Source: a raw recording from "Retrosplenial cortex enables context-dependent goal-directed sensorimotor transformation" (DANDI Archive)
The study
Thirsty head-fixed mice lick for water after a 3 ms single-whisker deflection, rewarded in only one of two background noises, which alternate every 20 trials; licking after a tone is always rewarded. It asks how context affects cortical activity between sensation and movement.

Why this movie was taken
One of many task recordings, not selected for its content. Awake female, about 14 weeks; left dorsal cortex through cleared skull, widefield. jRGECO1a (line inferred): brighter means more population calcium; single cells unresolved. One dF/F panel, black -1.4% to white +11.4%, each pixel's 25th percentile subtracted; anterior right, lateral up, midline along the bottom. Top right is outside the brain and can flicker. Blood volume also alters brightness; no haemodynamic, motion or bleaching correction here. Fifteen raw frames averaged per frame (0.15 s), 0.8 px smoothing, 2x enlargement; 0 to 29.85 s. Brown noise (whisker rewarded). Whisker deflection 2.9 s, lick ~3.2 s, water; no-stimulus trial 9.9 s, no lick response; deflection 25.9 s, lick ~26.4 s, water. Other movements unlisted. Approximate positions (x from left, y from top, %): whisker S1 (36,42), S2 (34,26), tongue/jaw S1 (61,41), tongue/jaw M1 (74,52), anterolateral motor (80,66), whisker M1/M2 (70,81), retrosplenial (43,90).

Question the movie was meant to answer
Does cortical fluorescence change around whisker deflections, licking and the no-stimulus trial, and if so where and when?

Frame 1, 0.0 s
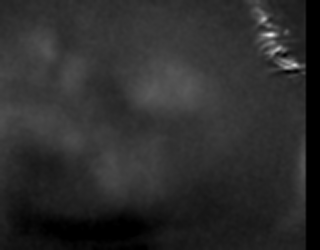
The left dorsal cortex of an awake, thirsty mouse is idling about 3 s before a whisker deflection, with low, uneven population activity. Its excitatory and inhibitory neurons form linked sensory and motor areas. From other work, a deflection signal travels through brainstem and thalamus to whisker S1 and S2, which project to whisker motor cortex. Reaching a lick then involves frontal areas, including anterolateral and tongue/jaw motor cortex, while licking itself sends movement and touch signals back to tongue/jaw areas. jRGECO1a reports the summed calcium that follows spiking and synaptic input, much of it probably from superficial dendrites and axons, and blood volume also contributes.

The experiment asks how this chain runs when brown noise makes the whisker touch worth a lick, and how it differs when no stimulus comes.

At present calcium is modestly raised in a lateral patch between whisker S1 and tongue/jaw S1, and more weakly in medial parietal or limb somatosensory cortex. Frontal motor areas are near baseline, and posterior midline cortex around retrosplenial is lowest. This mosaic probably reflects spontaneous activity, unlisted movement or arousal, although slow vascular changes could contribute. One frame cannot separate these.

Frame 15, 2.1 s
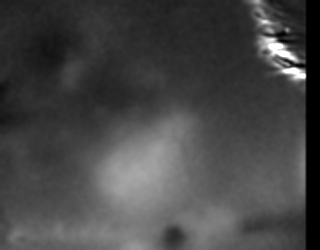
Medial sensorimotor cortex switches on abruptly about 0.8 s before the whisker deflection, so the cause is something other than that stimulus. Between 1.8 and 2.1 s, calcium climbs to roughly 7% in a field medial and anterior to whisker S1, probably hindlimb and forelimb somatosensory cortex. Weaker rises reach midline cortex, including retrosplenial, and whisker M1/M2, while whisker S1 and S2 stay low.

This pattern fits a spontaneous limb or postural movement, in which motor commands and returning touch and proprioceptive input drive neighbouring areas together. Brightening outside the brain at the same moment supports movement but also warns that brain motion may add to the signal, especially near the midline. A rise this fast is unlikely to be mainly vascular.

Earlier, the lateral patch faded while posterior cortex, perhaps visual, rose to nearly 4% by about 1.5 s and was already falling at 1.8 s. Cortex just posterior to whisker S1 dipped briefly, suggesting shifting spontaneous activity. The coming deflection will therefore meet an already active cortex.

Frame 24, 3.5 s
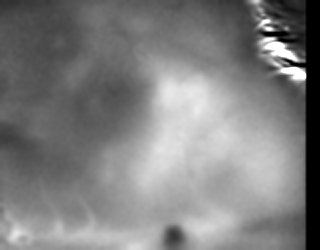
The cortex moves from a brief whisker-touch response to widespread lick-related activity. From 2.9 to 3.1 s, as the deflection arrives, a small calcium spot lights beside whisker S1 and stands about 1.3% above the surrounding cortex, roughly double its faint counterpart at 2.4 s, with a weaker rise near S2. It fades by 3.2 s. The same two sites light after deflections in another session of this mouse, and a brief touch is known to evoke such paired foci (PMC8285666), so thalamic input has very probably reached them. The limb field was still active when the touch arrived.

Tongue/jaw S1, tongue/jaw M1 and anterolateral motor cortex hold near 3% until 3.2 s, then climb together to 7-9% at 3.3 s, just after the lick, and to roughly 10% in tongue/jaw S1 by 3.5 s, while whisker S1 stays comparatively low. No rise leads the lick by a visible margin, so this probably combines motor commands with touch and proprioceptive signals from tongue, jaw and water; planning cannot be separated out here.

Midline and whisker M1/M2 signals peaked around 2.4 s, dipped to about 3% by 3.2 s and returned with the lick. Vessel-like streaks appear at both rises, and a mouse with a calcium-insensitive label also brightens along the midline, but not in tongue/jaw cortex, when it licks. Brain motion or blood therefore probably contributes at the midline.

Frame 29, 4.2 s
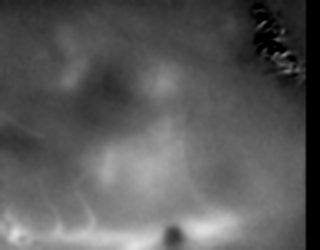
The broad lick-related activation is collapsing, leaving a few islands of calcium. Tongue/jaw S1 drops from about 10% to 3-4% by 4.2 s, most steeply before 3.8 s, and tongue/jaw M1 and anterolateral motor cortex fall with it. Because jRGECO1a itself takes roughly 0.1-0.4 s to lose half its signal, depending on how it is expressed (PMC6181368), spiking and synaptic input probably fell earlier and faster. The first lick and water contact may have driven cortex most strongly, with any later licks engaging it less, but the lick bout is not listed. Delayed blood-volume increase could deepen the fall.

The medial field, probably limb somatosensory cortex, outlasts this decline at roughly 6-7%, so posture or limb movement probably continues. A small patch also persists at the posterior-lateral edge of tongue/jaw S1, perhaps lip or snout cortex. Whisker S1 stays low, with no sustained touch signal, while a band posterior to S2 holds near 4%. Midline signal peaks later than tongue/jaw cortex, at about 3.9 s, and stays high; its persistent vessel-like streaks make motion or blood a likely contributor there.

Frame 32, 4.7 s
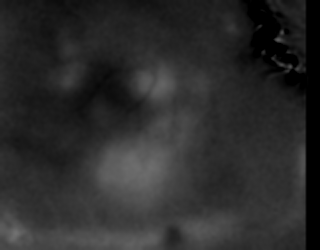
The cortex is settling after the lick, with calcium falling almost everywhere and only a few somatosensory islands standing above the rest. Tongue/jaw M1, anterolateral motor cortex and whisker M1/M2 approach baseline. The probable limb field drops from about 7% to 3-4%, mostly after 4.5 s, so the limb or postural drive inferred earlier is probably ending too. The likely lip or snout patch also weakens but remains distinct, perhaps because mouth contact or small orofacial movements continue.

So many areas falling together suggests a shared influence, such as movement or arousal subsiding and indicator calcium clearing. Rising blood volume could add to the fall: a thin dark vessel-like line now crosses the lip or snout patch, although a small brain shift could also expose it. Midline cortex falls steeply as its vessel-like streaks fade, supporting a motion contribution there. Whisker S1 returns to near zero without a late touch response.

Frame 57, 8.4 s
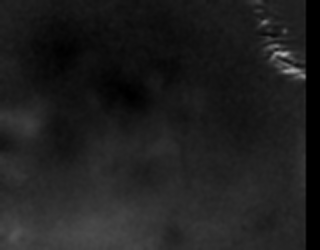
The cortex goes from the lick response into quiet, shifting spontaneous activity. The probable limb field falls to baseline by 5.1 s, while cortex posterior to whisker S1 dips briefly below it. That dip could be reduced input or light absorption by blood, although its recovery by 5.8 s seems quick for blood alone.

A patch near the probable lip or snout cortex, but about half a millimetre posterior to its place during the lick, reaches about 2% from 5.6 s, perhaps another part of the snout or whisker pad. Weak calcium extends posteriorly over whisker S1 by 7.2-7.4 s, collapses by 7.7 s as tongue/jaw S1 dips below baseline, and flickers back in both at 8.1 s; by 8.4 s whisker S1 lies below baseline. With no deflection listed, small snout or whisker movements, or local spontaneous input, could explain this. Far posterior, perhaps visual, cortex holds about 2.5% from 7.5 to 7.8 s and partly fades by 8.4 s, as retrosplenial cortex becomes modestly raised.

Tongue/jaw M1 and anterolateral motor cortex stay near baseline, arguing against another strong lick bout. The steadier signal outside the brain from 5.8 to 7.8 s also suggests less movement. This is the low starting state about 1.5 s before the no-stimulus trial.

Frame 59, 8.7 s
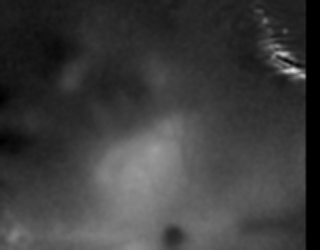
The probable limb somatosensory cortex switches on again about 1.2 s before the no-stimulus trial. Calcium there climbs from near baseline to roughly 3% at 8.6 s and 5-6% at 8.7 s. The field keeps nearly the same outline as it brightens, so its neurons are probably recruited together, with no wave visible at this frame rate.

It resembles the field that switched on before the whisker deflection, which supports a recurring spontaneous limb or postural movement with returning touch and proprioceptive input. The steep rise again points to neural calcium over a slower blood change.

Retrosplenial and medial frontal cortex, including whisker M1/M2, rise more weakly, consistent with movement or arousal, although brain motion may add signal near the midline. Small patches appear posterior to S2 and between whisker S1 and tongue/jaw S1. Whisker S1 itself only returns to about baseline, and tongue/jaw M1 rises little, unlike the broad lick response.

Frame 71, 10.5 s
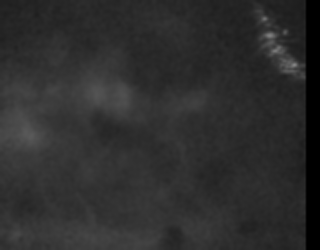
The limb-field burst runs its course before the no-stimulus trial, and no lick-like cortical response follows. Retrosplenial and medial frontal calcium fades first, by 9.0 s, while probable limb somatosensory cortex peaks near 7% at 9.2 s. As the field shrinks to a ridge along its lateral edge, activity spreads over whisker cortex: whisker S1 and S2 reach 3-4% at 9.5 s with no deflection, then fall by 9.8 s. Self-generated whisking as the movement ends could explain this. Limb cortex falls from about 4% at 9.6 s to 2% at 9.9 s, so its drive had largely ended by trial time and the decline is not a response to the trial.

After 9.9 s, tongue/jaw M1, anterolateral motor cortex and whisker M1/M2 stay near 1%, consistent with no lick. Tongue/jaw S1 shows only a patch of about 2%, far below its earlier 10%. Cortex around whisker S1 was already near 2% when the trial began and stays at 2-3% in shifting patches until 10.5 s, alongside a rise in posterior, perhaps visual, cortex. The site that lit with the touch at 2.9 s now lies slightly below its surroundings, so the trial without a stimulus leaves no touch-like spot there.

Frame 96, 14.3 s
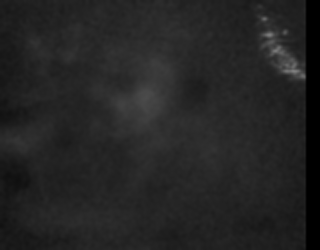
The waiting cortex, with no deflection or lick listed, alternates activity between posterior cortex and the probable limb somatosensory field. After 10.5 s the posterior and whisker S1 signals fade, and limb cortex rises to about 3% at 10.9-11.0 s. It is back at baseline by 11.3 s. Posterior, perhaps visual, cortex then builds over about a second to 5% at 12.9 s, with smaller patches near S2 and in probable auditory cortex by 13.2 s. By 13.4 s it has mostly gone and limb cortex reaches about 4%, before largely fading by 13.8 s.

Posterior activity also came before the limb bursts near 2 and 8.7 s, so the order may recur. Spontaneous visual-area activity giving way to movement could explain it, and brightening outside the brain at 13.2-13.5 s supports movement. These samples cannot show whether activity spreads between the areas.

At 11.7 s cortex around tongue/jaw S1 dips well below baseline, through reduced input or blood absorption. Frontal motor areas stay low, unlike the lick response. A patch near the probable lip or snout area, slightly closer to whisker S1, reaches about 2% at 14.3 s.

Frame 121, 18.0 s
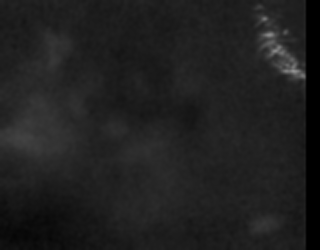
The waiting cortex keeps up a run of brief, spontaneous sensory activity, with no deflection or lick listed. By 14.8 s the patch near the lip or snout area has gone. Calcium instead reaches about 4% in a small area posterior and lateral to S2, probably in or beside auditory cortex, and 2% at whisker S1, alongside posterior, perhaps visual, cortex. Most of this collapses by 15.5 s. Activity then appears just posterior to whisker S1 at 16.1 s, reaches about 3% at 16.5 s as the limb field briefly touches 2%, and arcs around whisker S1 at 16.8 s; by 17.4 s cortex just anterior and lateral to whisker S1 is about 1% below baseline. Self-generated whisking or shared cortical or thalamic input could explain this. None of it is as focal at the touched site as the spot at 2.9-3.1 s.

The lateral patch returns in the same place at 16.8-17.4 s, suggesting one area being repeatedly recruited. No strong limb burst follows the 14.8 s posterior activity, weakening the suggested visual-to-limb order.

Posterior cortex rises again from 17.6 s, peaks near 3% at 17.9 s and is already fading at 18.0 s. A medial frontal patch anterior to whisker M1/M2 creeps up to about 1%; its slowness leaves vascular change possible.

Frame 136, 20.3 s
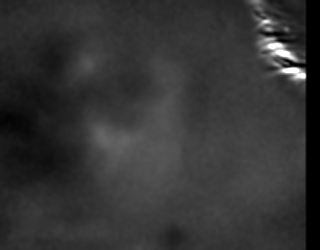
The waiting cortex moves from local sensory activity into another apparent movement episode, with no deflection or lick listed. The small area posterior and lateral to S2, probably in or beside auditory cortex, rises by 18.3 s, weakens, peaks near 4-5% at 19.2-19.4 s and collapses by 19.8 s. Background sound or spontaneous input could drive it. Cortex between whisker and tongue/jaw S1 dips sharply at 18.8-18.9 s and is back above baseline by 19.2 s, quick enough to favour a brief withdrawal of synaptic input over blood absorption alone.

At 19.7 s the probable limb field flashes to 3-4%, together with weaker midline and frontal signal, and is gone by 20.0 s, following posterior activity that faded after 19.1 s. This adds a case for the suggested visual-to-limb order, though both recur often enough for chance. So short an event suggests a small twitch or postural shift before the larger episode.

At 20.3 s weak signal extends into frontal cortex, with small peaks posterior to S2 and posteromedial to whisker S1, while tongue/jaw areas show no lick-like focus. Arousal or movement could recruit this breadth, but strong disturbance outside the brain means motion may inflate it.

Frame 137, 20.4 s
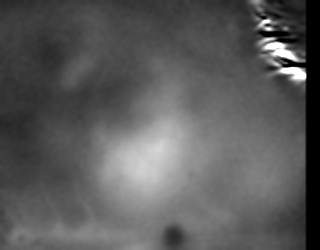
The probable limb somatosensory cortex fires its strongest burst so far away from a lick, with no deflection or lick listed. Its calcium jumps from about 2-3% to nearly 9% between two frames 0.15 s apart, so many neurons there were probably recruited almost together, too fast for blood volume to be the main cause. The peak now lies within the limb field, anteromedial to the weak patch seen at 20.3 s, though two frames cannot show whether activity spread between them.

Anterolateral motor cortex and whisker M1/M2 rise to about 4-5%. Tongue/jaw S1 rises to about 3-4% without a separate focus, unlike the lick response, while whisker S1 stays near 2%. This favours a vigorous limb or postural movement, with motor commands, returning touch and proprioceptive input, and arousal driving the wider cortex. Vessel-like streaks near the posterior midline suggest brain motion adds to the signal there.

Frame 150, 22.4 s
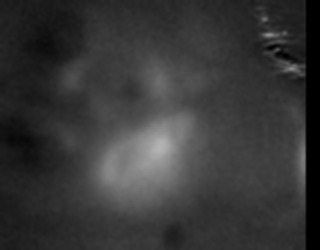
The probable limb somatosensory cortex fires in two phases, suggesting a movement that changes from one limb or posture to another. The first burst climbs to the 11.4% ceiling at 20.6 s in a posteromedial focus, contracts around it by 20.7 s, then falls to about 5% by 21.0-21.3 s. From 21.6 s the field fires again, passing the ceiling at 21.8 s, with its peak now nearly a millimetre anterolateral. From known mouse maps, hindlimb cortex lies posteromedial to forelimb cortex, so these foci may reflect hindlimb and then forelimb input; the limbs themselves are not visible.

Frontal motor cortex stays near 5% through the gap and rises to 6-7% with the second burst, fitting continued movement or arousal. By 22.1 s it falls sharply to about 2-3% together with midline cortex, as vessel-like streaks fade, so brain motion had probably inflated both. The limb field declines more slowly, to 7-8% at 22.4 s, consistent with continuing limb input plus indicator decay.

The probable lip or snout patch stands apart at 22.1 s, then weakens, perhaps reflecting orofacial movement. Whisker S1 stays comparatively low.

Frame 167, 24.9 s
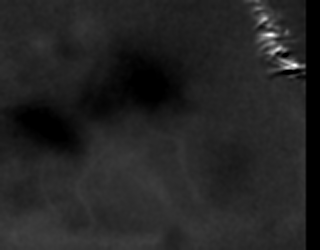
The vigorous movement episode gives way to flickering posterior suppression, leaving most of the cortex quiet about 1 s before the next deflection. As limb activity falls, its peak returns to a posteromedial focus, probably hindlimb, near 7% at 22.7-22.8 s, while whisker S1 and cortex just behind it rise to 3-4% without a deflection, perhaps from whisking as the movement ends. Posterior, perhaps visual, cortex then peaks near 6% at 23.1 s. Here limb activity precedes posterior activity, weakening the suggested visual-to-limb order.

A small dip posterior to whisker S1 at 23.7-23.9 s is followed by posterior calcium falling below the display floor at 24.0 s. The suppression is not sustained: posterior cortex recovers within a frame or two, then drops again at about 24.5 and 24.8 s, reaching retrosplenial cortex in the first two dips. By 24.9 s it has shrunk while a separate dip develops between whisker and tongue/jaw S1. Falls and recoveries of 1-2% within 0.15 s are too fast for blood volume and suggest repeated, local, synchronized silence, perhaps with inhibition. Persistent bright vessel-like lines may reflect brain displacement or vessel changes. Frontal motor areas remain low, so the touch will probably meet a quieter limb field than before the first trial.

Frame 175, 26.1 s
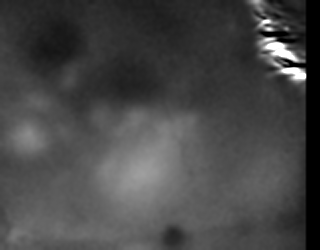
The cortex leaves its quiet state in a broad medial and frontal activation just after the 25.9 s deflection, before the lick at about 26.4 s. The probable limb field is still below 1% as the touch arrives, then reaches about 3% within 0.15 s and 6% at 26.1 s, peaking at the likely hindlimb focus. Whisker M1/M2 and anterolateral motor cortex rise to about 3%, while tongue/jaw S1 stays low. Touch may have triggered a postural movement or arousal, with lick preparation contributing, but a coincident spontaneous movement would look similar. Disturbance outside the brain supports movement and warns that motion may inflate the signal.

Whisker S1 probably responds too. The site that lit with the first deflection goes from slightly below its surroundings at 25.7 s to about 0.9% above them just after the touch, although it merges with the edge of the medial activation, and S2 barely rises. A weak patch at 25.1-25.5 s lay anterior and lateral to this site, so it was not the start of this rise.

Beforehand, suppression shifted into tongue/jaw S1 by 25.5 s, then eased. Posterior, perhaps visual, cortex rebounded from below the floor to 2-3% at 25.5 s and 5% by 26.1 s. That rebound began before the touch and favours a brief synaptic silence over blood absorption alone.

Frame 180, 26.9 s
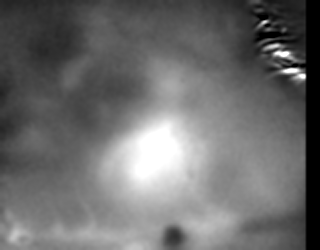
The cortex moves from the medial activation into a lick-related response, then into a powerful, separate burst in the limb field. The probable hindlimb focus peaks near 9% at 26.3 s and eases. Tongue/jaw S1 and M1 are already near 3% at 26.3 s, just before the listed lick (about 26.4 s), and with anterolateral motor cortex reach about 5-6% by 26.6 s, joined by the probable lip or snout patch. Unlike the first trial, part of this rise precedes contact with the spout, so lick commands, mouth opening or the spreading movement signal probably contribute before mouth touch does; they cannot be told apart here. Tongue/jaw S1 stays well below its earlier 10%, so lick responses vary, perhaps because this one followed strong suppression.

By 26.9 s limb cortex jumps from about 7% past the ceiling within 0.15 s, from the hindlimb focus into probable forelimb cortex, while tongue/jaw areas hardly change. A vigorous limb or postural movement fits better than licking alone. Limb activity also followed both licks in another session of this mouse, so reaching for water may engage posture; returning midline vessel streaks warn of motion. Whisker S1 shows no further distinct response, and the posterior patch, which peaked above 7% at 26.3 s, fades.

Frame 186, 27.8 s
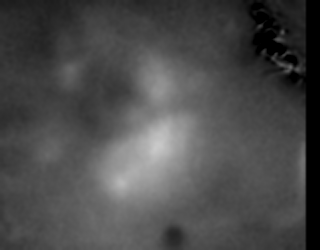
The movement burst ends in frontal and midline cortex while somatosensory areas outlast it. The limb field spreads to its widest extent at 27.0 s, reaching further into probable forelimb cortex, and still has a core above the ceiling at 27.4 s. By 27.8 s it is near 8%, split into a forelimb peak and a small posteromedial focus, probably hindlimb or trunk. Continuing posture and touch input could sustain it, along with slow indicator decay.

Tongue/jaw S1 reaches its highest level since the lick, nearly 7%, at 27.0 s and holds about 6% until 27.4 s, so further licking or the spreading movement signal probably drives it. It and frontal motor cortex then fall to about 3% by 27.8 s, as midline vessel streaks vanish. The widespread signal and streaks also dip together at 27.2 s and rebound at 27.3 s, so brain motion probably inflates both.

The probable lip or snout patch sharpens, peaks near 8% at 27.3 s and is still about 6% at 27.8 s, perhaps through mouth contact, while tongue/jaw M1 fades. Limb and lip areas also outlasted the first lick response, along with a band posterior to S2, which now condenses into a small spot. Whisker S1 stays comparatively low.

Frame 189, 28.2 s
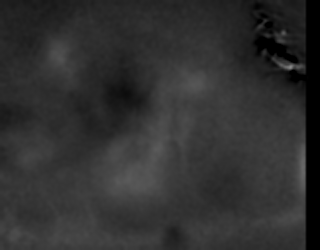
The vigorous movement episode is ending in limb and mouth cortex, which go from strongly active to nearly quiet within half a second. The sharp hindlimb or trunk focus fades first, by 27.9 s. The forelimb peak eases from about 8% to 5-6% by 28.1 s, then halves by 28.2 s, leaving a broad posteromedial remnant near 2-3%. The probable lip or snout patch fades too, while a weak spot remains at the lateral edge of tongue/jaw S1.

Limb and mouth drive has probably stopped abruptly: halving in 0.15 s is about as fast as jRGECO1a clears in transgenic neurons (half-time 0.11-0.18 s, PMC6181368), so little input need remain. Blood could deepen the drop. Dark vessel-like lines emerge across forelimb cortex by 28.1 s, over a second after the burst began, as expected if active tissue draws in blood. A line appeared at a similar delay after the first lick, although brain motion could also expose them.

Cortex at the anterolateral edge of whisker S1 sinks to or slightly below baseline, through reduced input or blood absorption. A small patch posterior and lateral to S2, possibly auditory, appears at 28.2 s.

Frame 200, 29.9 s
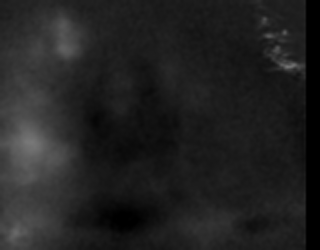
The cortex ends the recording quiet in front and active behind, as the movement episode gives way to spontaneous posterior activity. By 29.1 s limb, tongue/jaw and frontal motor cortex are near baseline. The calmer signal outside the brain fits movement having stopped. The probable lip or snout patch rises once more to about 3% at 28.7 s, then dips below baseline by 29.3 s, perhaps as mouth-related input ends.

Posterior, perhaps visual, cortex reverses from a dip at 28.8 s to about 4% by 29.9 s. Cortex between it and whisker S1 goes dark at 29.6 s, then partly recovers, too briefly for blood alone. Retrosplenial cortex dips at 29.3 s, recovers, and reaches the floor by 29.7 s, so brief loss of input probably contributes there as well as any blood absorption. The probable auditory patch fades, then returns.

Across the movie, both licks brought tongue/jaw and frontal activation and the no-stimulus trial brought none. The same whisker S1 site stood out most after the two deflections, clearly the first time and less securely the second; repeated trials would be needed to measure it.

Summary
In brown noise, a thirsty mouse can lick for water after a whisker touch. From other work, touch signals reach whisker S1 and S2 through the thalamus, frontal areas help produce the lick, and mouth feedback returns to tongue/jaw cortex. Here, much of the calcium signal came instead from unprompted activity. Probable limb somatosensory cortex fired near 2.1 s and 8.7 s, before the first two trials, and more strongly at 20.4-21.8 s, between trials; movement is the likely cause. The first deflection lit a small spot beside whisker S1 at 2.9-3.1 s. Around the first lick, tongue/jaw and anterolateral motor cortex rose at 3.3 s, with tongue/jaw S1 reaching about 10% by 3.5 s, and largely fell by 4.7 s. The 9.9 s no-stimulus trial met a fading limb burst and followed an unprompted whisker S1 and S2 rise at 9.5 s. Flickering posterior suppression around 24-25 s preceded the second deflection. Medial and frontal activation then began just after the touch at 25.9 s, tongue/jaw areas joined by 26.3-26.6 s, and limb cortex passed the display ceiling at 26.9 s. The recording ended with frontal cortex quiet and posterior cortex active.

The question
Yes, with limits. Fluorescence rose around both licks: tongue/jaw S1 and M1 and anterolateral motor cortex reached 7-10% at 3.3-3.5 s and, less strongly, about 5-6% at 26.6 s and 6-7% at 27.0 s, during the limb burst. The first rise appeared only after the lick began; the second had started just before it. No comparable rise followed the no-stimulus trial (9.9-10.5 s). The deflections gave a small sensory signal: one site beside whisker S1 stood out from its surroundings more just after the two touches (by about 1.3% and 0.9%) than at any other time, and not after the no-stimulus trial. The match to this mouse's responses in another session makes the first secure; the second overlaps a medial rise, and S2 was weak. That medial and frontal rise preceded the second lick, but touch, preparation and coincidental movement cannot be separated. Midline signals are least trustworthy, because a calcium-insensitive control mouse also brightens there when licking. Three trials, uncorrected blood and motion effects, and only one noise context leave context dependence untested.

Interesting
1. Limb cortex twice shifted its peak by nearly a millimetre from a posteromedial to an anterolateral focus (20.6-21.8 s and 26.3-27.0 s). This could be hindlimb then forelimb engagement during a postural adjustment. The shift is clear, but its meaning is a guess. Limb video and somatotopic mapping in the same mouse would test it.

2. Posterior, perhaps visual, cortex fell below the display floor at about 24.0, 24.5 and 24.8 s, recovering within a frame or two between dips, then rebounded past 5% by 26.1 s. Repeated synchronized synaptic silence after movement could do this. I am fairly confident it is largely neural, because blood volume cannot reverse within 0.15 s. Electrophysiology, haemodynamic correction and pupil tracking would help.

3. A patch just behind the approximate auditory position lit repeatedly in nearly the same place (14.8, 16.8-17.4, 18.3-19.5 and 28.2-29.9 s) without listed tones. Fluctuations in the noise, sounds the mouse makes, or spontaneous input could drive it. Confidence in its recurrence is high, and in its identity low to moderate. Tone mapping and alignment to recorded sound would test this.

